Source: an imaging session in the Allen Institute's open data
# Rare bursts and easy rewards: one motor cortex neuron in control of a water port

For half an hour, a single neuron near the surface of a mouse's motor cortex decided whether the mouse got water. The neuron had a powerful signal to offer: a large calcium burst that could bring the water port to the mouth in about a second. Yet more than three quarters of the rewards came without one. They were earned by small fluctuations in the cell's brightness, which only partly followed the surrounding network.

The bursts followed a different rule. Some were triggered by the start of a trial, and the others tended to arise just as a quiet network began to stir. They mattered most late in the session, when the mouse fell into runs of failure that often ended with a burst. Meanwhile the clearest change of the session took place in other cells, whose responses to trial start and to reward grew several-fold.

## The circuit and the task

The upper layers of motor cortex combine local activity with signals about touch, movement and reward. A brain-computer interface lets the experimenter choose which neuron matters, then watch how the circuit copes. In published work with this task, the chosen "conditioned neuron" roughly doubled its activity within 40 trials while most neighbours changed little, and brief bursts produced most of the port's movement (Daie and colleagues, bioRxiv preprint, 2026).

Here the subject was a head-fixed female mouse, about four months old. Two-photon calcium imaging followed 179 cells in a field about 830 µm wide, 121 µm deep in primary motor cortex, near the top of layer 2/3. The field was new that day, and the mouse's earlier training is not recorded. An injection 40 days before had labelled scattered patches of cells. The records name neither the calcium indicator nor the targeted cell type, so these cells cannot be assumed to be pyramidal neurons.

Each trial began with the port withdrawing and a tone sounding. Whenever the conditioned neuron's brightness exceeded a lower threshold, the port stepped closer, and a brighter signal moved it faster. Nine steps within 10 seconds made water available. The next trial could not begin until the neuron had dimmed again.

The mouse earned 131 rewards in 173 trials. After trial 78, the experimenter paused for about two minutes and reset the thresholds. Success was 94% before the pause and 61% after it. Licks and port steps were measured, but pupil and body movements were not available. Everything below describes one session in one mouse.

## Small fluctuations earned most of the water

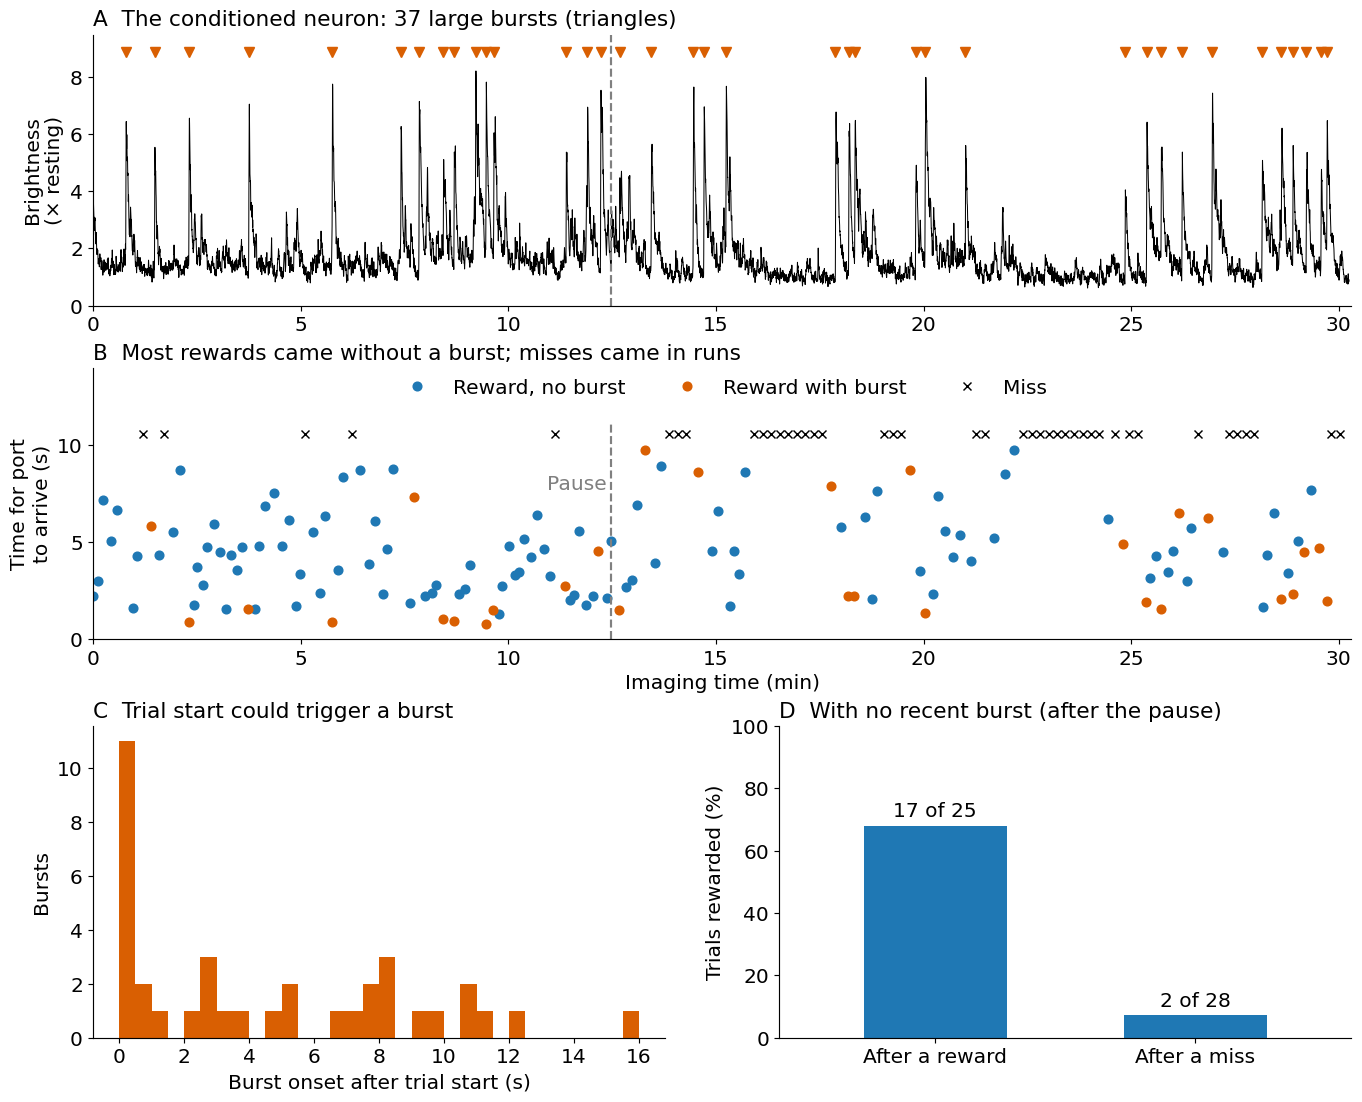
The conditioned neuron produced 37 large bursts, about 1.2 per minute both before and after the pause (panel A). A typical burst added 4.7 times the cell's resting brightness, rose in about 0.6 seconds and faded with a time constant of about 4 seconds. "Burst" here means a large calcium event, since spikes were not recorded. The task did not create these events: four occurred in 77 seconds of rest beforehand.

Only 29 of the 131 rewards involved a burst (panel B). Counting events half as large raises the share from 22% to 33%. Nor were the other rewards merely living off the tail of an earlier burst: 66, mostly before the pause, came with no burst in the trial or in the preceding 15 seconds. The lower threshold sat so close to the cell's ordinary level that its signal was above threshold for two thirds of the time before the pause. The port could simply creep in.

Between bursts, the cell's brightness partly followed the neuropil, the mesh of labelled axons and dendrites between cell bodies. The correlation was 0.66 with the neuropil around it and 0.52 with neuropil more than 300 µm away. Some of this is stray light from nearby fibres, which the interface could not tell from the cell. After the pause, stray light could explain roughly a quarter to a half of the brightness difference between rewarded and missed trials without bursts. The remainder probably reflects modest firing in the cell itself.

Bursts also carried a cost. On rewarded trials they shortened the port's median journey from 4.4 to 2.2 seconds, but their slow decay lengthened the wait for the cell to dim from 0.4 to 2.9 seconds. Before the pause the effects cancelled: counting misses, trials with a burst yielded 5.8 rewards per minute and trials without yielded 5.9. Only afterwards did bursts pay, at 4.7 against 2.9. While small fluctuations were enough, the circuit had little to gain from bursting more, which may explain why bursts did not dominate as they do in the published work.

## Bursts came at trial start, or out of quiet

Eleven of the 37 bursts began within half a second of trial start, where chance would place about two (panel C above). That trigger was fast but unreliable, working on 6% of trials. It worked about equally often before and after the pause.

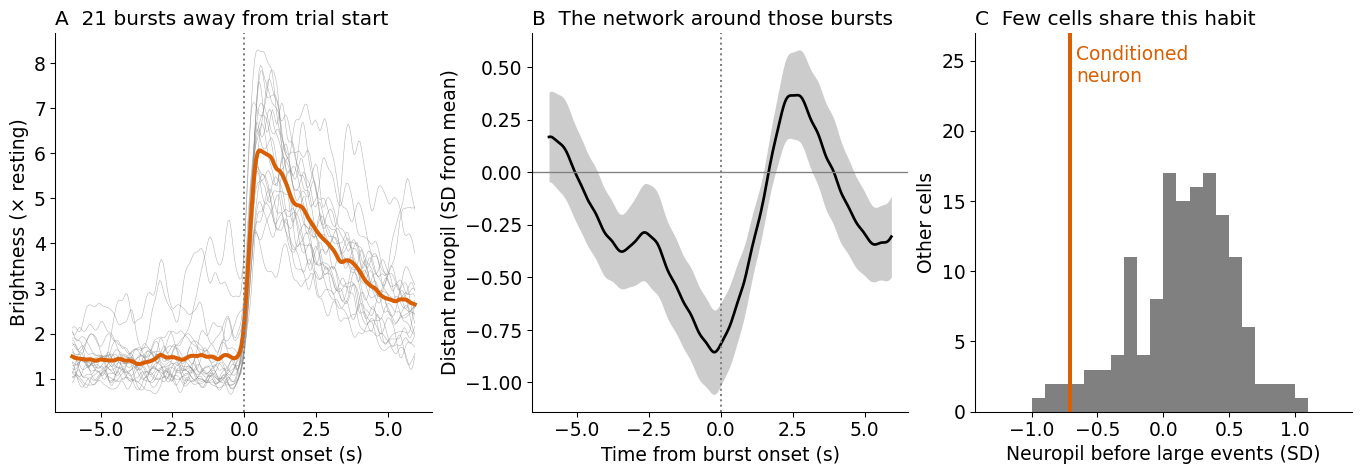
The 21 bursts well separated from trial start had an unexpected setting. In the second or so before they began, distant neuropil was 0.7 standard deviations below its mean, and it was below its median in 17 of the 21 cases. Moments matched for stage of the trial showed a dip of only 0.1 standard deviations (p < 0.001), or 0.35 when also matched for the cell's own brightness (p = 0.01).

The lull ended as the burst began, before the port had time to respond. Distant neuropil turned upward. Cells that respond to trial start, described below, gave on average about 60% of their usual start response with no tone to prompt it (p < 0.01 against equally quiet moments). The network then climbed to a peak about 2.5 seconds later, by which time the port had usually arrived and the mouse was drinking.

This preference for quiet was unusual. Among 143 other cells with enough large events, 72% produced them when the network was more active than average. Only five favoured quiet more strongly than the conditioned neuron did. The image showed no unusual motion at burst onset. Licking preceded only 2 of all 37 bursts within a second, although licks register only when the tongue reaches the port.

The same cell therefore related to its network in two ways. Its low-level signal rose with the network, while its bursts favoured the end of a trough. One guess is that a single input drives both the bursts and the start-responsive cells, arriving sometimes with the tone and sometimes with an unmeasured movement or a jolt of arousal. It might work best after quiet because inhibition is then weak, or because rest lets a burst-generating calcium current recover from inactivation.

## Success and failure came in runs

After the pause, misses came in runs, the longest lasting nine and ten trials. A miss followed another miss 27 times, against 14 expected from shuffled outcomes. On trials with no current or recent burst, the mouse succeeded 17 times in 25 after a reward, but only twice in 28 after a miss (panel D of the first figure). Of seven runs of two or more misses that ended in success, five ended with a burst in or just before the successful trial.

Success also lingered after bursts. Trials with no burst of their own succeeded 33 times in 42 within 30 seconds of one, but only 7 times in 34 later. This accounts for part of the apparent effect of the previous reward. Beyond 30 seconds, the mouse succeeded 5 times in 9 after a reward and twice in 25 after a miss.

The new thresholds are the obvious suspect for the decline, since the brightness needed for full speed rose by 45%. However, the lower threshold fell by 9% at the same time. A rough replay of trials without bursts gives nearly the same port speed under either setting. What clearly changed was the signal: the low end of the brightness read by the interface fell by 28%. Other cells held their brightness across the pause, which argues against a sudden shift in focus, though slow drift may have contributed.

During the runs of misses, the cortex still registered each trial. Cells that respond to trial start kept 83% of the response they gave during runs of success. Average activity in reward-responsive cells fell to 40%, as expected with no water to respond to, while the remaining cells stayed at 84%. There was a hint of a lapse at the onset of failure: on the first miss after a reward, the start response was only a third of its usual size (ten trials, p = 0.02).

The outcome was largely set in the conditioned neuron before the trial began. With no recent burst, the cell was already 55% brighter in the second before a rewarded trial than before a miss. Distant neuropil was only 13% brighter, and that difference vanished in the trial's first two seconds.

The cell thus seemed to move between more and less active states, each lasting several trials. One possible cause is a feedback loop through the animal, in which a drink keeps the cell active enough to earn the next one, and a burst restarts the loop when it stalls. Slow swings in arousal or in the cell's own excitability could produce the same runs without reward causing anything, and this session cannot separate these accounts.

## One group marks the start, and another unfolds after reward

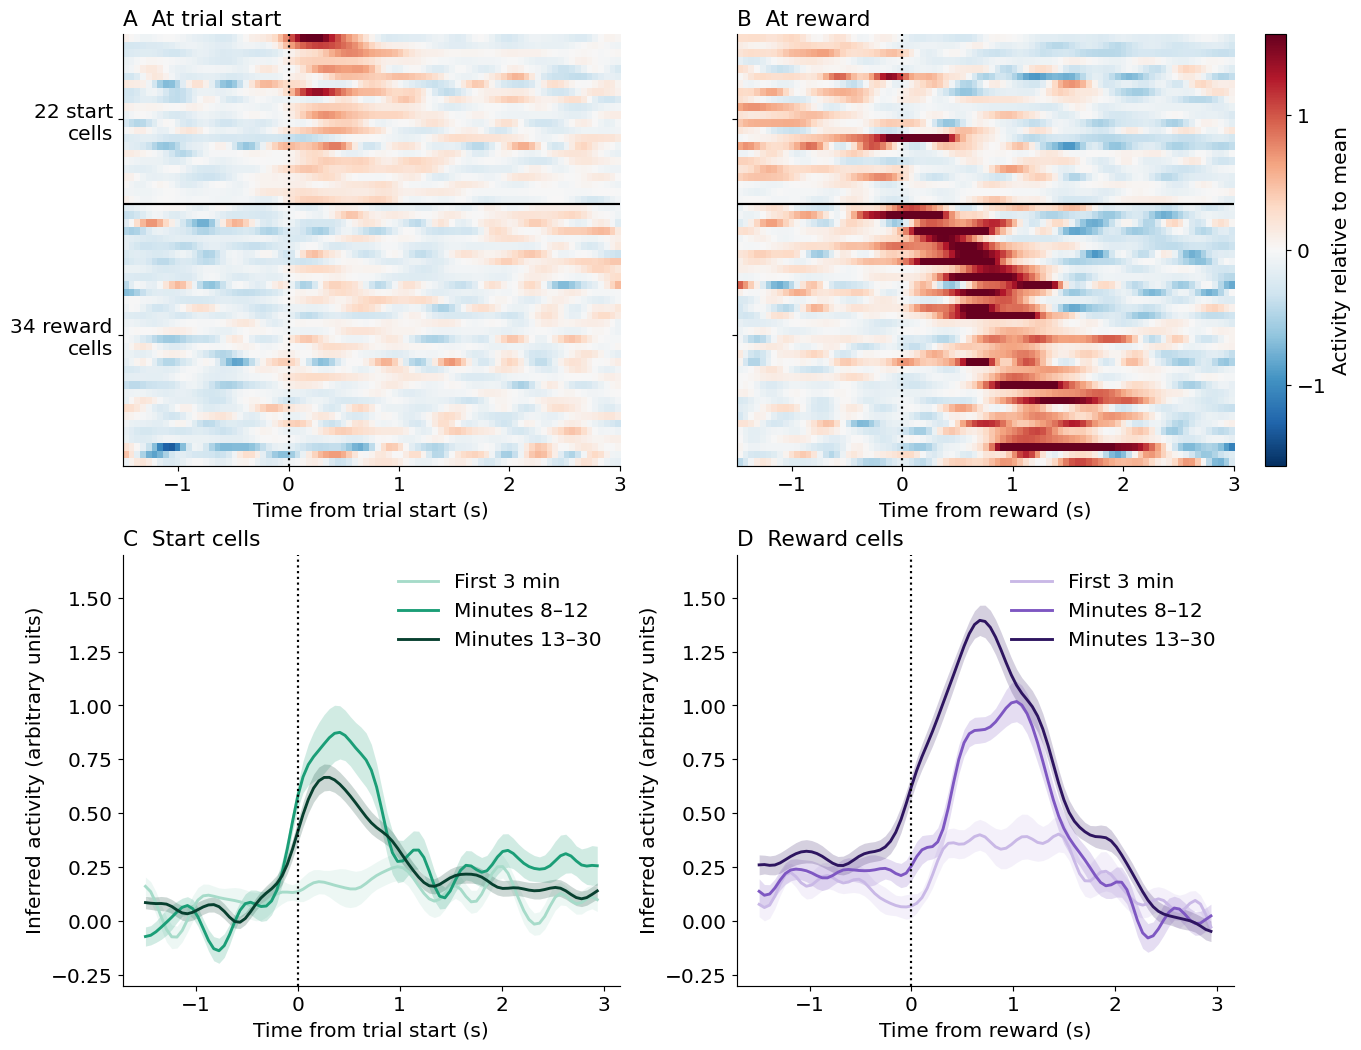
Trial start clearly excited 29 of the 179 cells (16%), and reward excited 34 (19%). These counts are conservative, since including weaker responses brings each to about a third of the cells. Six cells belonged to both sets, about the overlap expected by chance. Setting aside those six and the conditioned neuron leaves 22 "start cells". The figure shows activity with the indicator's slow decay removed, and the order of cells in the upper panels comes from different trials than those displayed.

Start cells responded almost at once, peaked within about half a second and largely subsided after one second. The tone and the port's withdrawal were only 0.14 seconds apart, so either could be the stimulus. Reward reduced activity in at least 20 cells, nine of which were among those excited at trial start.

The 34 "reward cells" took turns. Their peaks ranged from 0.05 to 1.75 seconds after the rewarded lick, with most between 0.4 and 1.3 seconds. The order repeated across alternate trials (rank correlation 0.83) and across the pause (0.70). Eleven cells peaked later than the typical last lick, at 1.1 seconds. Later cells also had somewhat slower calcium signals (rank correlation 0.44), so the indicator may exaggerate the spread.

Licking alone did not reproduce this response. In 37 bouts of dry licking, the mouse made about seven licks in 1.5 seconds, compared with about eight for water. Yet the reward cells rose only about 30% as far above their average, and 30 of the 34 were more active with water. They showed no clear extra response to the first reward after a miss, although only nine such rewards followed the pause.

The sequence may follow the stages of drinking, from contact with water to swallowing and stopping, or it may reflect a reward signal reaching cells with different delays. It is not stray light, because all 34 reward cells survived a stricter subtraction of neuropil. The start response was more diffuse: 18 of 29 cells survived, and 75 appeared responsive when no neuropil was subtracted.

## Responses grew around the conditioned neuron

In the first three minutes, start cells hardly responded at all (panel C above). By minutes 8 to 12 their response had grown in nearly all of them and was five to six times larger, a rough figure because it began so small. It stayed at about four times its initial size after the pause. When start cells were instead chosen using only the trials after the pause, 23 of 25 showed the same early growth.

The reward response grew for longer (panel D). It was 2.7 times its initial size by minutes 8 to 12 and about four times after the pause. Licking changed little, staying between 7.5 and 9.4 licks per reward.

Drifting focus probably explains part of this, since the largest signals in the remaining cells also grew, by 1.3 to 1.5 times. But that is well below the growth of the task responses. The start response still tripled in start cells whose resting brightness stayed within 15%, and in the neuropil, which depends little on focus. It also grew when trials were matched for the wait beforehand.

The conditioned neuron changed more modestly. Its response to trial start had no clear upward trend before the pause. Between the first and second halves of that period, its mean brightness rose 25% and its bursts went from five to ten. Twenty-six other cells increased their activity more, which still leaves it in the top sixth, close to the typical rank in the published work. The port's median journey shortened from 4.5 to 3.2 seconds, a change within trial-to-trial variation (p = 0.18). With nine of the first ten trials already rewarded, there was little pressure to learn.

The growth of the task responses could reflect strengthening of inputs that carry task events. A change of state is at least as plausible. The neuropil kept the same typical brightness through the session, but its swings grew by about 70% and its lulls deepened, as might happen if a restless mouse settled down. A cortex that is continuously stirred by fidgeting would leave less room for a distinct response to each event.

## Cells that act together need not be neighbours

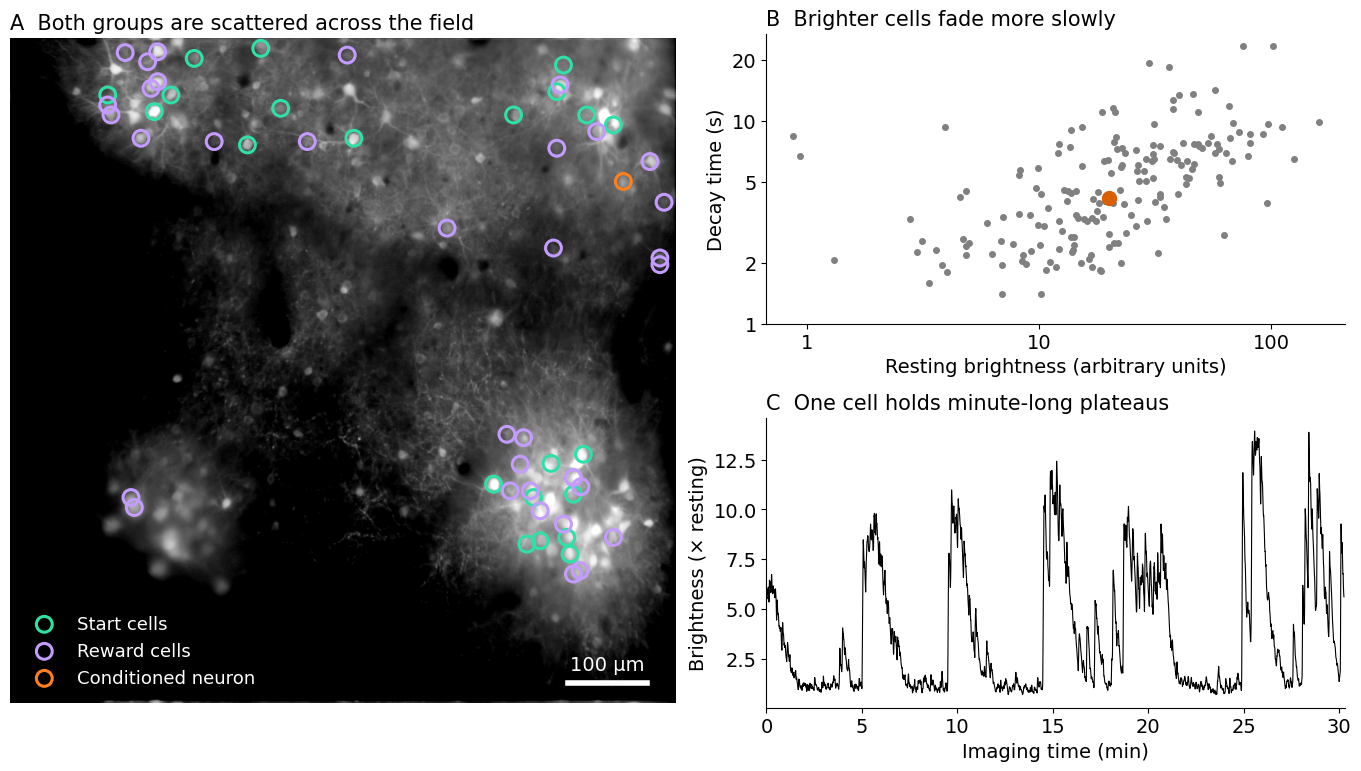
Start cells and reward cells were intermingled across the labelled patches (panel A). Distance mattered only modestly for shared activity. Pairs of cells 30 to 100 µm apart had a mean correlation of 0.07, against 0.045 for pairs more than 300 µm apart. Role mattered more: among distant pairs, the correlation was 0.17 for reward cells, 0.10 for start cells and 0.03 for the remaining cells.

Much of that similarity comes from responding to the same events. Distant reward cells shared only a little of their variation from one reward to the next (correlation 0.05, above shuffled trials). The strongest single pattern across all cells accounted for just 9% of the variance. Even so, neuropil in separate patches rose and fell together, with correlations of 0.35 to 0.76.

This is what a weak, widespread input would produce when each cell adds large events of its own. The common part stands out only when many fibres are pooled. It became more prominent as the session went on, with the correlation between distant cells rising from 0.02 in the first minutes to 0.06 after the pause, although drifting focus may contribute here too.

## Bright cells had slow calcium signals

Calcium signals in this field faded slowly, with a median time constant of 4.5 seconds. Decay depended on resting brightness (rank correlation 0.62; panel B above). It took 2.7 seconds in the dimmest third of cells and 7.3 seconds in the brightest third. The conditioned neuron, in orange, was typical.

One bright cell went much further (panel C). It rose to around ten times its resting brightness and stayed elevated for 65 to 146 seconds, on six occasions roughly five minutes apart. Another episode was under way when imaging began. Each outlasted many trials, and the surrounding neuropil barely followed it. This could be persistent firing or a failure to clear calcium.

The simplest explanation for the broader trend is that abundant indicator binds calcium and prolongs its own signal. Many bright cell bodies here looked filled, without a dark nucleus. Other work links such filling to abnormal calcium signals, seen as early as four to six weeks after injection (Geng and colleagues, eLife, 2022). Event durations here therefore should not be read as durations of firing. The slow decay also became part of the task, because it set the wait that followed each burst.

## What remains open

The identity of these cells is the largest gap. Sparse labelling and dendrites radiating from some cell bodies would fit interneurons, but that is a guess. Interneurons expressing the peptide VIP are known to signal reward throughout cortex, where about three quarters of those imaged did so in one study (Szadai and colleagues, eLife, 2022). Reward excited only a fifth to a third of the cells here.

What the session does show is that high success in a single-neuron task need not require large bursts or much learning. With a threshold close to its resting level, this cell earned most rewards through modest activity, helped by light from the surrounding fibres. Its most distinctive signal stayed rare, and became valuable mainly when that background activity fell away.

